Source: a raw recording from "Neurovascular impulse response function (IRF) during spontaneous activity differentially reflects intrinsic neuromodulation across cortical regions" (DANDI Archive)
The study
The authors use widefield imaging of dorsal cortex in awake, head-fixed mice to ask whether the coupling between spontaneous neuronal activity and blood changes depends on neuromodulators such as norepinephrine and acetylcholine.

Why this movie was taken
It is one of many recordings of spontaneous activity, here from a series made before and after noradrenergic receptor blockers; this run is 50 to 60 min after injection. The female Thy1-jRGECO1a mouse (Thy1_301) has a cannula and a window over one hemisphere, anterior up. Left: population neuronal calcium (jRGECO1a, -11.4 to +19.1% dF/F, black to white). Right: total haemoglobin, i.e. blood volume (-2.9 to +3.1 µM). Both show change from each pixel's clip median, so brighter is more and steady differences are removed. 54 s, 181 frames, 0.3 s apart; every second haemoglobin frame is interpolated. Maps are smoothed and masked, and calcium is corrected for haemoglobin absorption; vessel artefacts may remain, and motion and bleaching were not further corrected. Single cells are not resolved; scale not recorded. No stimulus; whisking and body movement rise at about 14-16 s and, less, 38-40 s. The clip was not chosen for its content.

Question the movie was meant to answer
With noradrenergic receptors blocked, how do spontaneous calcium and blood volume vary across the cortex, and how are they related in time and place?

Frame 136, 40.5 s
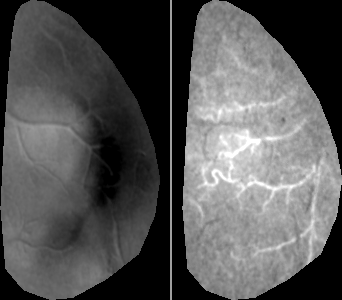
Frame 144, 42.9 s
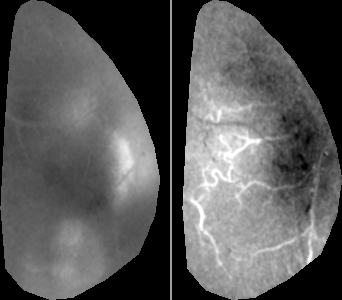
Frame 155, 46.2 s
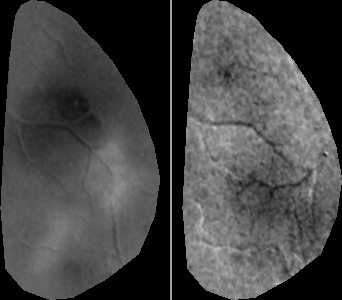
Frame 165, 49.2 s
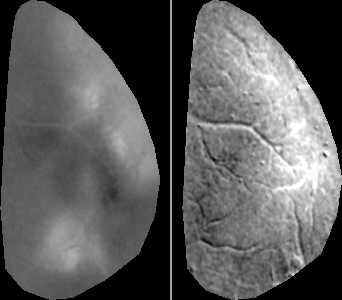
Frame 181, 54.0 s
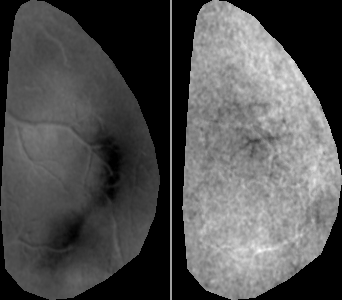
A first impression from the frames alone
Both loss and gain of blood sweep from lateral to medial along the same artery. Seen: the whole parietal artery is engorged at 40.5-41.4 s. Its lateral end fades and the tissue there is dark at 42.9-44.7 s, while the medial twigs become a dark star only at about 46.2-47.7 s. The lateral half is bright again at 49.2 s and the medial twigs at 50.7-52.2 s. After the first movement, by contrast, medial branches filled first (16.8 s) and the lateral trunk later (18.3 s). Established: arterial endothelium and muscle can conduct dilation along the wall. Inference: the direction may be set by where drive changes first, and a constriction or loss of dilation may travel as well as a dilation. Staggered local neuronal drive or upstream pressure could give the same order.

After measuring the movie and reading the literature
Blood-volume front crosses cortex, not just one artery
In a resting mouse given noradrenaline-receptor blockers, blood volume fell and then rose from the side of the cortex towards the midline over about 2.5 seconds, as a broad front shared by tissue and artery; local nerve-cell activity fits this fall better than the rise, but did not predict such delays across the 34 events tested.

Is blood lost and regained in order along one parietal artery, and does a signal travel in its wall?

First, what failed. If staggered local neuronal activity sets the order, local calcium should predict each event's delay. Across 34 events in four blocked movies it did not: rank correlation 0.11, sign right in 20 of 34, hardly better than assuming no delay. A wall signal could not be tested, since diameter, flow and endothelial coupling were not measured.

The order itself is real in both focal changes. The artery's half-change times run from 41.7 s laterally to 44.3 s medially for the fall, and from 46.6 to 49.2 s for the rise. Only measured frames were used, and removing a motion template leaves the bands unchanged. Median subtraction and spatial smoothing should not create such a delay.

The artery is not special. Eight of eight strips displaced in front of or behind it have the medial end later, and timing maps show a broad front. Laterally, tissue changes slightly before the vessel; subtracting tissue leaves a stagger of about 1 s. The proposed medial-first filling after the first movement is not supported, though a fall at 24-33 s is medial-first.

For this event local drive is still the leading explanation. Medial calcium was strong with the 38-40 s movement while lateral calcium dipped. A kernel fitted before 40 s places both ends of the fall within 0.2 s, although it misses the middle by up to 1 s. For the most medial tissue, held-out local calcium beats delayed lateral calcium in 8 of 8 tests. Against this, the medial rise is much larger than predicted, kernels from the other mouse fail, and in middle cortex delayed lateral calcium wins 5 of 8 tests, mostly narrowly. Conduction, a vasomotion wave or upstream pressure may contribute; which one is not known.

Along the artery, 28 of 40 events in the four blocked movies are lateral-first and 5 medial-first. The direction is consistent in two movies of another blocked mouse, but not in this mouse ten minutes earlier, and absent at baseline and in an unblocked male. The baseline signal is small, fast and movement-laden, so no drug effect is claimed.

The record does not mention such a sweep; the paper was not found. The nearest paper opened, PMC12159494, describes haemodynamic travelling waves in inflamed rat cortex and cites similar waves in awake mouse arterioles; conducted dilation is also in print. What remains is a further case of a known kind, with calcium recorded alongside.

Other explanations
1. Vascular conduction or a travelling vasomotion wave adding to local drive; ~0.3 as main cause of the order. For: in 38-54 s on the artery, lateral-calcium prediction with delays rising 0 to 2.4 s fits at r 0.95-0.84, against undelayed local calcium 0.94-0.58 (delay chosen freely, few cycles). In the middle band (0.5-0.6 of width), lateral calcium with a trained delay beats local calcium in 5 of 8 held-out half-tests, mostly narrowly. Adding lateral calcium helped the mid band from main to rec_16137809 (0.51 to 0.62). Residuals after local calcium still have lateral leading in main (maximum at the edge of the lag window), weakly in the two movies of mouse 302. Against: broad front, tissue slightly ahead of vessel laterally; medial band 0 of 8; adding lateral calcium gave no gain for medial Hb in 4 of 4 cross-movie tests at the moderate penalty (one small gain, 0.70 to 0.74, at the strongest); no fixed direction in rec_16137809.
2. Upstream perfusion or pressure, ~0.1. Fits a lateral-first order and the under-predicted medial rise; medial-first events argue against a fixed order. Not separable from 1 without diameter or flow.
3. Slower medial response, ~0.05. Pooled kernel peaks 3.0, 3.6, 4.2 s in mouse 301 but 1.8, 1.8, 1.8 s in mouse 302; cannot explain medial-first events.
4. Motion, interpolation or display artefact, ~0.02. Measured frames only, template removed, tissue shows it.

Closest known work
Nearest opened: PMC12159494 (passages): ~0.1 Hz haemodynamic travelling waves in a rat neuroinflammation model, passing between penetrating vessels; cites Broggini et al. 2024 Neuron for long-wavelength travelling vasomotion waves in cortical arterioles of awake mice (Broggini not opened). Same: slow blood-volume fronts over large cortical distances. Different: LPS rats, functional ultrasound; no adrenergic blockade or calcium prediction in the passages read.
PMC12337775 (opened, passages): evoked dilation spreads along arteries of awake mice at ~4.1 mm/s, 1.5 mm/s without Cx37/40. Different: evoked dilation spreading from the driven site; here spontaneous, both signs.
PMC7481125 (opened, passages): retrograde evoked dilation 1.15 mm/s, total haemoglobin ~1.6 mm/s.
PMC7758068 (opened, passages): large [HbT] oscillations and 0.1 Hz power in NREM sleep; no propagation in passages read. Sleep state is unmeasured here.
PMC10592480 (opened, passages): haemoglobin follows delayed, low-passed calcium in awake Thy1-jRGECO1a mice.
PMC6286957: abstract only, gap junctions in evoked pial dilation.
Left as new: only the description of such fronts of both signs with simultaneous calcium under noradrenergic blockade, in 3 of 4 blocked movies from 2 mice.

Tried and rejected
Calcium kymograph of a check ignored the 10 px panel displacement; redone. Medial-first filling at 17 s not supported. My first claim that local drive mainly explains the order (0.7) was lowered after the event-level test failed. Half-time detection in the baseline movie latched onto different fast peaks; only its cross-correlation lag is used. Predicted rise times of 52.9 s in a check are mis-picks on weak traces. Cross-mouse kernels failed. In-sample band fits (medial 0.92 vs 0.61, middle 0.74 vs 0.93 in 38-54 s) are superseded by held-out fits. No speed in mm/s: scale not recorded.

